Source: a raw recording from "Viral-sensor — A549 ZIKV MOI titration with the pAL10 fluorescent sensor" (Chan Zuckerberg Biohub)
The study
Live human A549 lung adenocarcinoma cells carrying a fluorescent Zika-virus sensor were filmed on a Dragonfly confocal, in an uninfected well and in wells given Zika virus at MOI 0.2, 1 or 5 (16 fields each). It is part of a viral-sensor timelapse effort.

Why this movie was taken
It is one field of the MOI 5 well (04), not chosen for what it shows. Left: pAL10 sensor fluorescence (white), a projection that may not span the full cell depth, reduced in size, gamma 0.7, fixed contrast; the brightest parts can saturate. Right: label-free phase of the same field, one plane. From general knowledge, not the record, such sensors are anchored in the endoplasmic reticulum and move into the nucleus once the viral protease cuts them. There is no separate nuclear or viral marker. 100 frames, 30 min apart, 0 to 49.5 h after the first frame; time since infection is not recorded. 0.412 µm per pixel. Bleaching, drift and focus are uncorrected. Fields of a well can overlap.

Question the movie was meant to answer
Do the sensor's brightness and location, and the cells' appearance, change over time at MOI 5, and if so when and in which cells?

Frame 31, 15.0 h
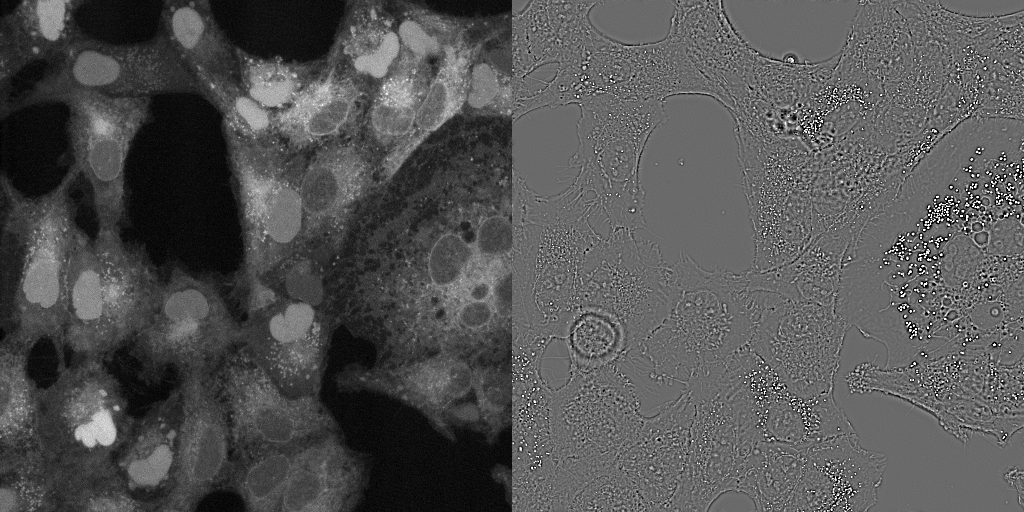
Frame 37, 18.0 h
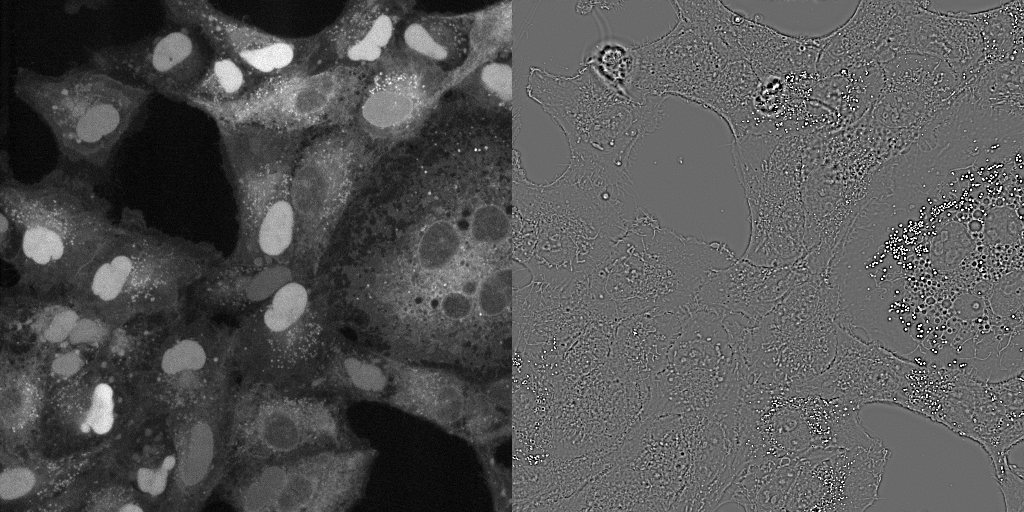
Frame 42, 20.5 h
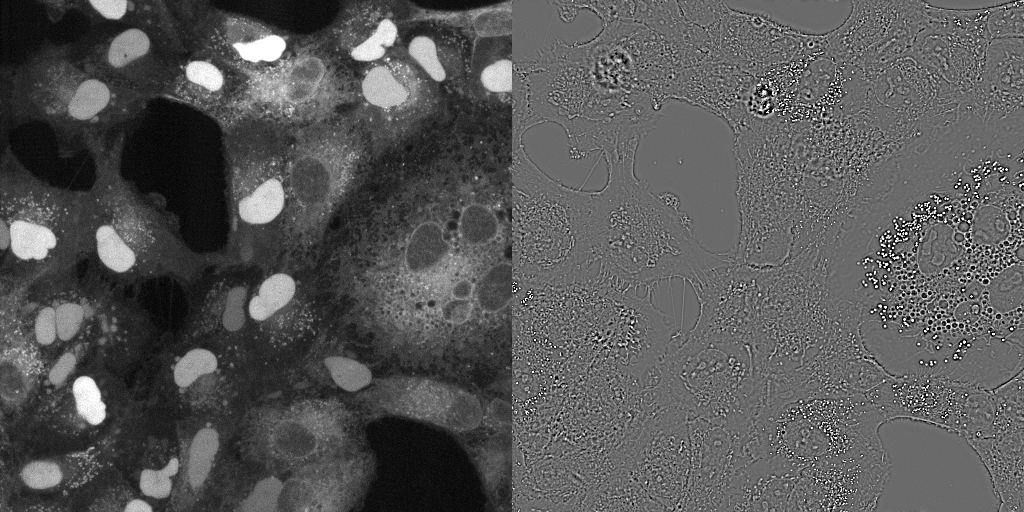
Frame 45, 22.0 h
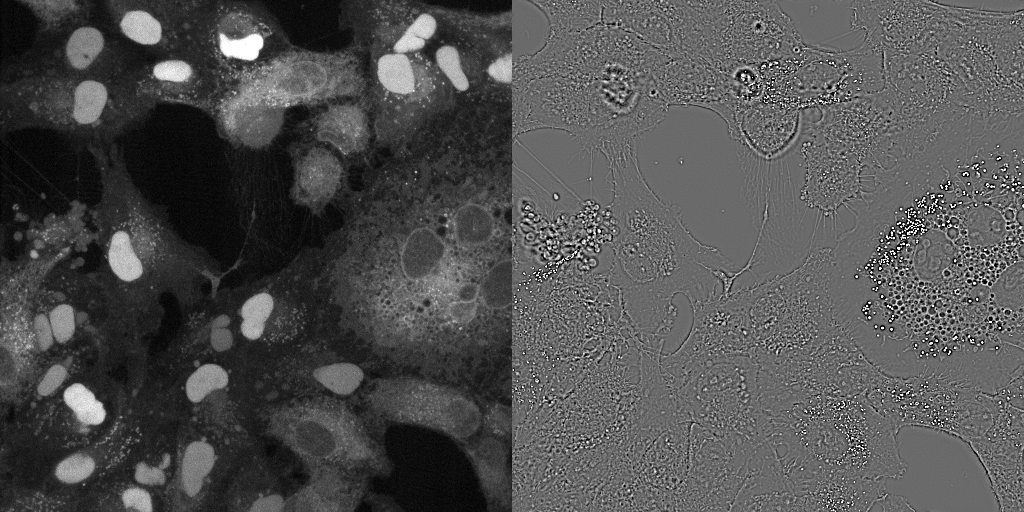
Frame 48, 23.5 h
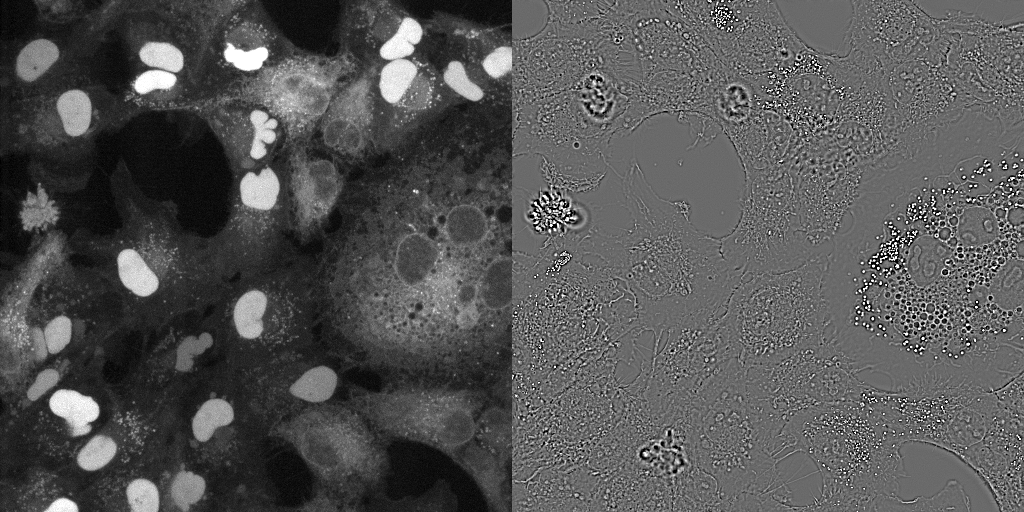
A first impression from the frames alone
Mitosis looks slower in reporter-positive cells than in uncut cells of the same field. Frames: positive cells take about 1-1.5 h (21.0 to 22.5, 33.0 to 34.5), about 2 h (24.0 to 26.0) and about 3 h (round from 13.5, respread by 16.5) from loss of the nuclear boundary or rounding to two bodies or respreading. One (37.0-39.0) never divides and is lost. Uncut cells with a sensor-poor centre are two bodies one frame later (7.0-7.5, 12.0-12.5, 31.5-32.0, 35.0-35.5, 43.5-44.0, 48.5-49.0 h). Inference: protease activity or replication delays spindle assembly or checkpoint release, which would also fit the three-nucleus outcome after the longest case and the death of the cell that never divides. Caveats: few cells, 30 min sampling, and different start marks. Release of nuclear sensor marks envelope breakdown directly, whereas a dark centre may mark a later stage.

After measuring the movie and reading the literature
Some sensor-positive Zika-infected cells divide slowly
In three possibly overlapping views of one Zika-infected well, 2 of 6 dividing cells with cut sensor stayed in division for about 1.5 to 3 hours, but whether cut-sensor cells are slower in general depends on which start mark is used, and the cause is untested.

The tests that would decide this are missing: a chromosome marker, blind scoring with equal marks, timing of bright-reporter uninfected cells, and a protease-only condition. What follows is a count from three possibly overlapping fields of one infected well and one uninfected field.

When a cell with cut sensor enters mitosis, its nuclear sensor floods the cell and later refills two nuclei. I found six such cells that divided. Two of six were long by any count. One glows evenly for four frames, contracted in phase, 1.5-2.5 h elapsed. The other stays one shrinking body for four to five frames. The other four take at most about 1.5 h from full loss of the nuclear outline. Two further cells stay outside the test: one with faint nuclear sensor that is long and ends with several unequal nuclei, and one that rounds and ends in fragments, where mitosis is not proven.

The start mark matters. In four of the six, sensor leaks while the nucleus is still outlined. One cell with a single lobed nucleus leaks twice, at 34.5 and 38 h, and does not divide. So release alone does not mark mitosis.

Without leak frames, the difference from all 28 control mitoses gives p=0.025, from uncut cells of the same well 0.07, and without the two slow cells 0.25. With leak frames it gives 0.0012, 0.0077 and 0.015, and none of six positive cells is a one-frame mitosis against 19 of 28 controls. That second result speaks for the reader. My control counts include mottled-nucleus frames where visible, so it may be the closer match; but early changes are easily missed in the small tiles used. I therefore cannot settle whether cut-sensor cells are slower in general. Nine of 28 controls also took two or more frames, five of them uncut cells in the infected well.

Sampling at 30 min, non-blind scoring and a projection that may hide stacked daughters could each change a count by about a frame.

Cause is untested. Nuclear brightness is accumulated product, and some uncut cells were already infected. The nearest opened result is mitotic catastrophe with multilobed nuclei in Zika-infected neural progenitors. Cleavage of septin-2 and kinesin-5 by the protease is a mechanism already proposed. A similar A549 reporter exists, suggested for mitosis studies. The record has no paper. What would be new is duration by sensor state in single live cells, and the kinesin-5 paper that might bear on it could not be opened.

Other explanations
1. General slowing of cut-sensor cells, as the reader saw it (about 20%). For: inclusive counts, 0 of 6 with n=1 against 19 of 28; E and F would add to it. Against: strict count p=0.07 against uncut cells of the same well and 0.25 without C and J; small, non-blind sample.
2. Landmark and display bias only (about 15%). For: leak precedes loss of outline in B, D, J and H; leak occurs without mitosis; controls mostly read in small tiles. Against: C and J are long by the strict mark too and shrink in area; C is contracted in phase.
3. Late culture, light, reporter expression or existing polyploidy rather than infection (about 15%). For: five of 14 uncut MOI 5 mitoses take 2-5 frames, several late; four of 14 uninfected take 2-3. Against: no scored uninfected mitosis exceeds 3 frames.
Mechanism (protease delaying spindle assembly or checkpoint release) is a sub-question of the best reading and rival 1 and is untested. Nuclear brightness is accumulated cut product, and the brightly cut G has n=2.
The failed cell E may be ordinary death rather than mitosis; undecided.

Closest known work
Nearest opened for the finding: PMC9093132 (passages): Zika mitotic catastrophe, multilobed nuclei, micronuclei and chromosome bridges in human neural progenitors; milder in U-2 OS, Vero and HEK293. Same outcome type; the passages show fixed-cell staining, not durations.
Nearest opened for the method: PMC5850402 (passages): A549 with an ER-tethered Zika NLS-GFP reporter, filmed every 10 min; suggests using it to study mitosis. The passages time nuclear signal and apoptosis, not mitosis.
PMC5303270 (passages): from the abstract, extra centriolar-protein foci and impaired spindle positioning, studied in HeLa, RPE-1 and brain-derived lines; the search for duration, delay and time-lapse returned only a methods passage, no mitotic timing.
PMC13392929 (passages): reviews Zika protease cleavage of septin-2 (failed cytokinesis) and kinesin-5 (potential mitotic defects), a mechanism already proposed.
PMC5180086 (abstract only): mitosis abnormalities and death in infected neural progenitors.
PMC8100630 (kinesin-5; attempted, not in the open collection): cited in the review; whether it times mitosis is unknown.
PMC9640912 (abstract only): live ER reporter in dengue infection.
Left as new, if real: per-cell mitotic duration by sensor state in live A549 cells.

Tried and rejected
A vanishing-nucleus detector recovered B, C, D, E, G, J and H but also leaks, merges and shape changes. Its other hits were not inspected closely, so the positive list may be incomplete.
Displays of the second uninfected movie and enlarged controls failed at the picture limit and give no evidence. Most control durations come from 250-pixel tiles.
J's hand centre at f67 missed the cell (value 19); recentred in a check it is one body (99th percentile 91).
'Uncut' cells are not proven uninfected: two became positive later (field 003003 f31-33, n=2; field 000000 f56, n=1).
My first draft gave only the strict p values; the inclusive ones, which favour the reader, are now reported.

PROJECTION AND SAMPLING: 30 min sampling alone gives about half an hour of error either way. The projection may miss the tops of rounded cells (F is dim at f30-32 and was followed in phase), and daughters stacked in depth could look like one body and lengthen n, notably for J. Gamma and saturation hide the true size of the nuclear drop in bright cells but do not add frames. No time averaging or excerpting: all 100 frames were kept.

